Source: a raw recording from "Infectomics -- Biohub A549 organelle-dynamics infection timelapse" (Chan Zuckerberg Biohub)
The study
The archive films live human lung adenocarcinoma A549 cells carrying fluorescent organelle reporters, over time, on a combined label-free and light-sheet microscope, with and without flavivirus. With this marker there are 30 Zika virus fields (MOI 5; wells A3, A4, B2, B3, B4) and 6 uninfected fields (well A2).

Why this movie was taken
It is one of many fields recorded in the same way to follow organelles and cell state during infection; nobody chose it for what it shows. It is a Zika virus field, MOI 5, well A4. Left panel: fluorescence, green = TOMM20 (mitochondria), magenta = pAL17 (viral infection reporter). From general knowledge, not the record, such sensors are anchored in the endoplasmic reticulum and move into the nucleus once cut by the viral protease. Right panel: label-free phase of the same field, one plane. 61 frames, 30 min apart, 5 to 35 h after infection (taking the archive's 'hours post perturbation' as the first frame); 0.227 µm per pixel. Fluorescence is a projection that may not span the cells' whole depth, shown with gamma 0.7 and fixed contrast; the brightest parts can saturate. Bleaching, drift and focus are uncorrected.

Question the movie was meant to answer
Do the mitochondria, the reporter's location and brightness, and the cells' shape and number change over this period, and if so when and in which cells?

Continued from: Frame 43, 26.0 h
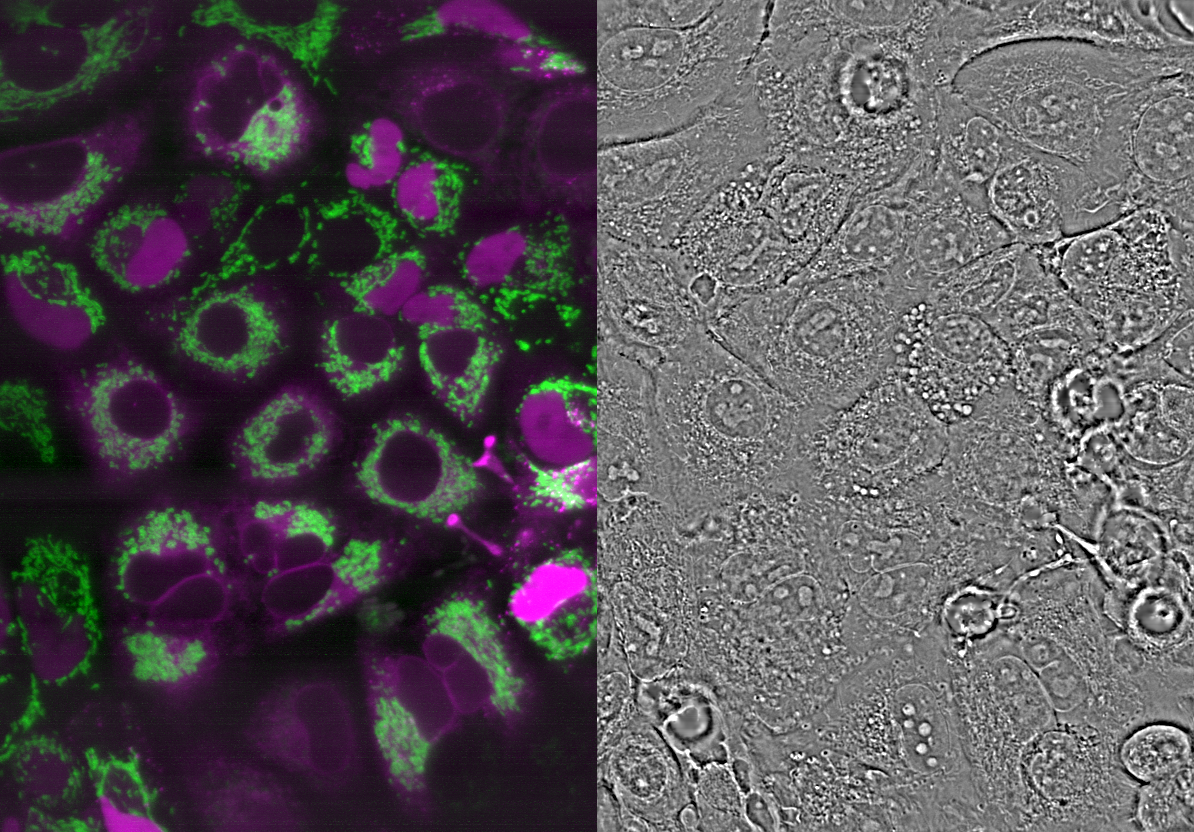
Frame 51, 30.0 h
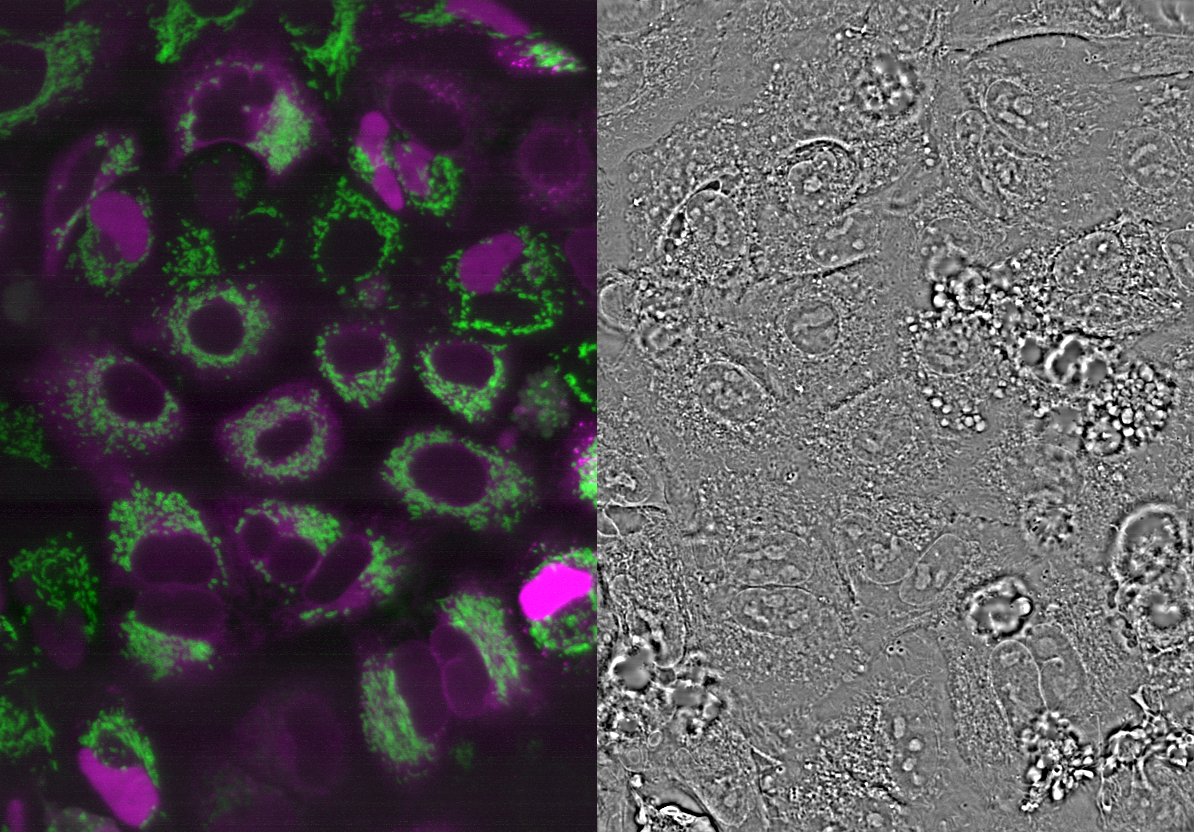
Death now falls heavily on cells with pAL17-filled nuclei. A left-hand one loses its nuclear signal and mitochondrial pattern by 26.5 h and blebs. One at the right edge keeps its filled nucleus until 28.5 h, but by 29.5 h a dim, vesiculated body occupies its place. Both daughters of the lower pAL17-positive pair also die, one by 29 h and its sister by 30 h, leaving blebs in phase and little fluorescence. Their retained mitochondria until shortly before collapse suggest an abrupt switch such as apoptosis, followed by membrane leakage; viral ER stress could drive it.

The link between filling and death is loose in time: the strongly expressing cell and several other filled-nucleus cells survive, while two reporter-poor cells at the lower right collapse by 29.5 h. The upper sisters' nuclei become narrow and distorted. Central cells with pAL17-poor nuclei keep their perinuclear mitochondria. Cycling has not stopped: a dim pAL17 cell at the upper right rounds at 27.5 h with a dense central bar and is flat again with a smaller, re-formed nucleus by 28 h, so it probably divided, its other daughter lying outside the field. I see no new nuclear filling.

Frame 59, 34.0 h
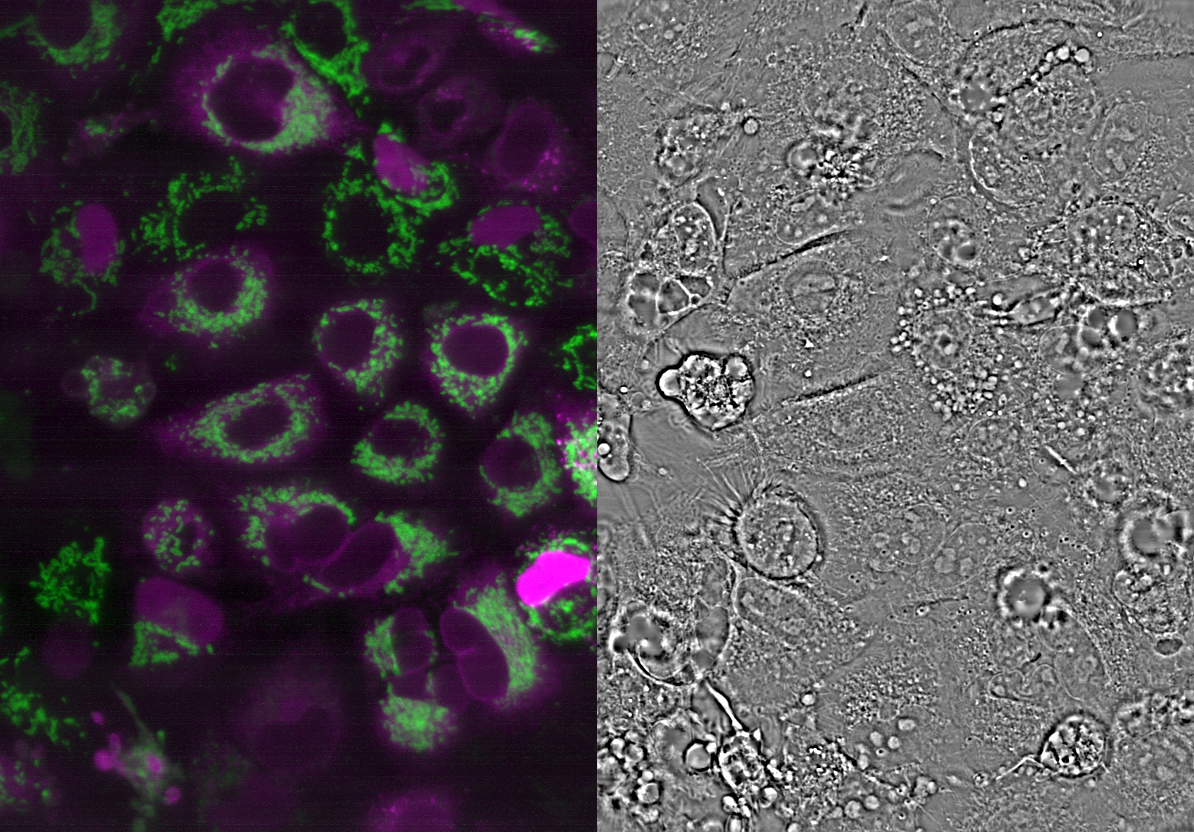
The layer is still dividing and dying at once, and one nucleus gives a new candidate for protease activity. In the lower cell of the left facing pair, nuclear pAL17 rises steadily from 31 h to about two and a half times its 30 h level by 34 h, with no division, while its mitochondria compact below it. The upper partner's nucleus stays flat until it rounds. That fits late reporter cleavage, though crowding could also concentrate the signal. The partner is a sphere on retraction fibres at 33.5 and 34 h with scattered TOMM20, so it is probably in mitosis.

Three other cells divide. The large central cell rounds by 32.5 h and is two daughters by 33 h, an elongated TOMM20-rich cell at lower right rounds at 33 h and splits by 33.5 h, and a dim pAL17 cell at the top right splits by 34 h. Their new nuclei stay pAL17-poor.

Death also reaches a central-left cell without a filled nucleus, blebbing by 32 h, and an upper-left neighbour by 31.5 h. One upper sister with a filled, narrow nucleus collapses into blebs at 31 h while its twin survives, and the lower-left filled-nucleus cell breaks into beaded fragments by 33 h. Nuclear pAL17 is therefore neither necessary for death nor immediately fatal: the strongest still persists.

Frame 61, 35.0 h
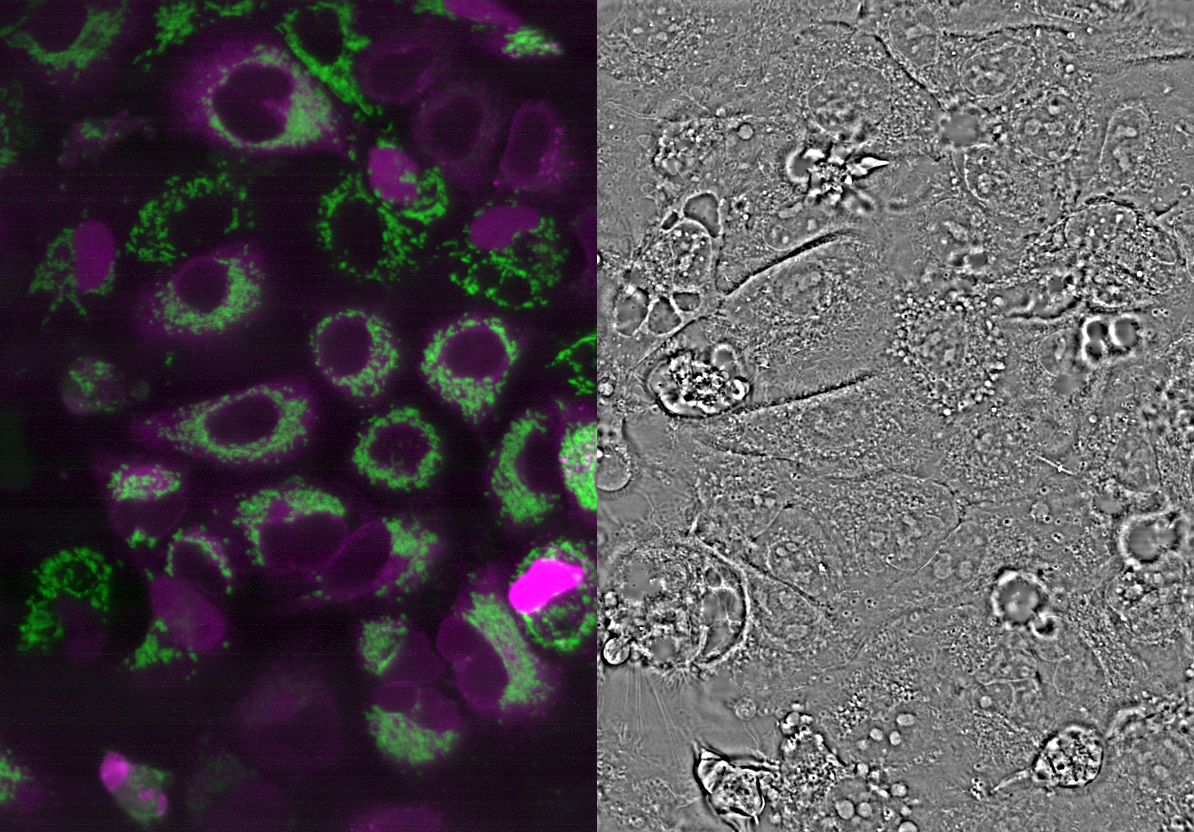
The layer ends the recording still dividing and dying. The rounded partner in the left facing pair was in mitosis: it splits by 34.5 h, and by 35 h its two daughters have flattened, with TOMM20 drawn from scattered pieces into a cap and an arc beside re-formed nuclei. Those nuclei do not fill strongly with pAL17, so division alone need not fill a nucleus, which supports cleaved reporter in the earlier filled pairs. The neighbour keeps its raised nuclear signal without dividing, so late cleavage remains plausible, though crowding still could contribute.

At lower left, the beaded dying cell shrinks to an angular remnant with one bright pAL17 body. A cell cluster beside it disappears, and the adjoining cell draws back on retraction fibres, baring substrate; lost neighbours probably loosened its attachment.

The strongest filled nucleus survives to the end, and the central cells keep pAL17-poor nuclei and perinuclear mitochondria. Responses therefore stay cell by cell. Uninfected fields end with few blebbing remnants and no comparably bright nuclei, so infection probably drives the filling and raises the death rate, although no single death can be assigned to Zika.

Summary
A549 cells constantly remodel their mitochondria while dividing, adhering and migrating. Zika protease should release pAL17 from the ER into nuclei. At 5 to 15 h the layer mainly proliferated: dividing cells scattered their TOMM20 networks, split within about an hour, then rebuilt perinuclear threads. From about 10 to 11 h pAL17 began to accumulate in interphase nuclei without division, first in upper and upper-right cells, then by 11.5 to 14 h in the strongly expressing cell, the oval cell and right-edge neighbours. A dengue study with a similar sensor saw translocation begin near 8 h and reach half its maximum near 14 h (PMC9640912).

From about 18.5 h, blebbing deaths joined division and recurred to at least 33 h. Apoptosis followed by membrane leakage is the likely reading. Divisions at 21 to 22 h, probably 28 h, and 33 to 34.5 h show that cycling never stopped. By 35 h dead remnants and bared substrate lie beside intact central cells with pAL17-poor nuclei.

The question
Largely yes. pAL17 fills nuclei in a subset from 10 to 17 h, leaving distinct filled and unfilled populations; one late candidate rises from 31 h. Fading cytoplasmic puncta are not evidence, since uninfected cells lose them too, probably partly by bleaching. Mitochondria fragment temporarily in mitosis and compact or lose signal in dying cells, while most survivors keep perinuclear networks. Filling itself causes no visible mitochondrial change at first. Shape changes through mitotic rounding throughout and blebbing collapse from 18.5 h. I made no full count, so net number is unresolved. In the uninfected fields (one well, some sharing cells) no comparable filled population appears and blebbing bodies stay rare, while a second Zika well shows both. Infection is therefore the probable driver of filling and of excess death, but without viral staining no single cell can be assigned.

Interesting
1. Sister cells inherit reporter state, but not reliably fate. Two pAL17-positive pairs refilled their nuclei after dividing at 21 to 21.5 h. The lower sisters died by 29 and 30 h; of the upper pair one collapsed at 31 h and the other lived to 35 h. Inherited cleaved reporter explains the refilling; unequal viral load or death-protein levels could separate fates. Confidence is moderate for re-import, low for fate. Track many pairs against unrelated neighbours, with a caspase reporter.

2. Nuclear filling often precedes death, but with no fixed delay. Three followed cells died about 7 to 12 h after filling, while the strongest nucleus, filled from about 12 h, survived to 35 h; cells with cytoplasmic or little reporter also died. Survival could reflect stress tolerance, or high signal simply more reporter. The observation is firm, its cause uncertain. Normalise cleavage to total reporter and stain viral RNA afterwards.

3. Early stress can reverse without lasting rescue. The narrow bright cell stopped blebbing by 8 h, crawled to a new place with its reporter still cytoplasmic, then died by 19.5 h. The granule-filled cell contracted and re-spread around a deeply lobed nucleus and survived. Recovery is clear, its cause is not. Compare such cells in infected and uninfected wells with a caspase reporter and a nuclear envelope marker.

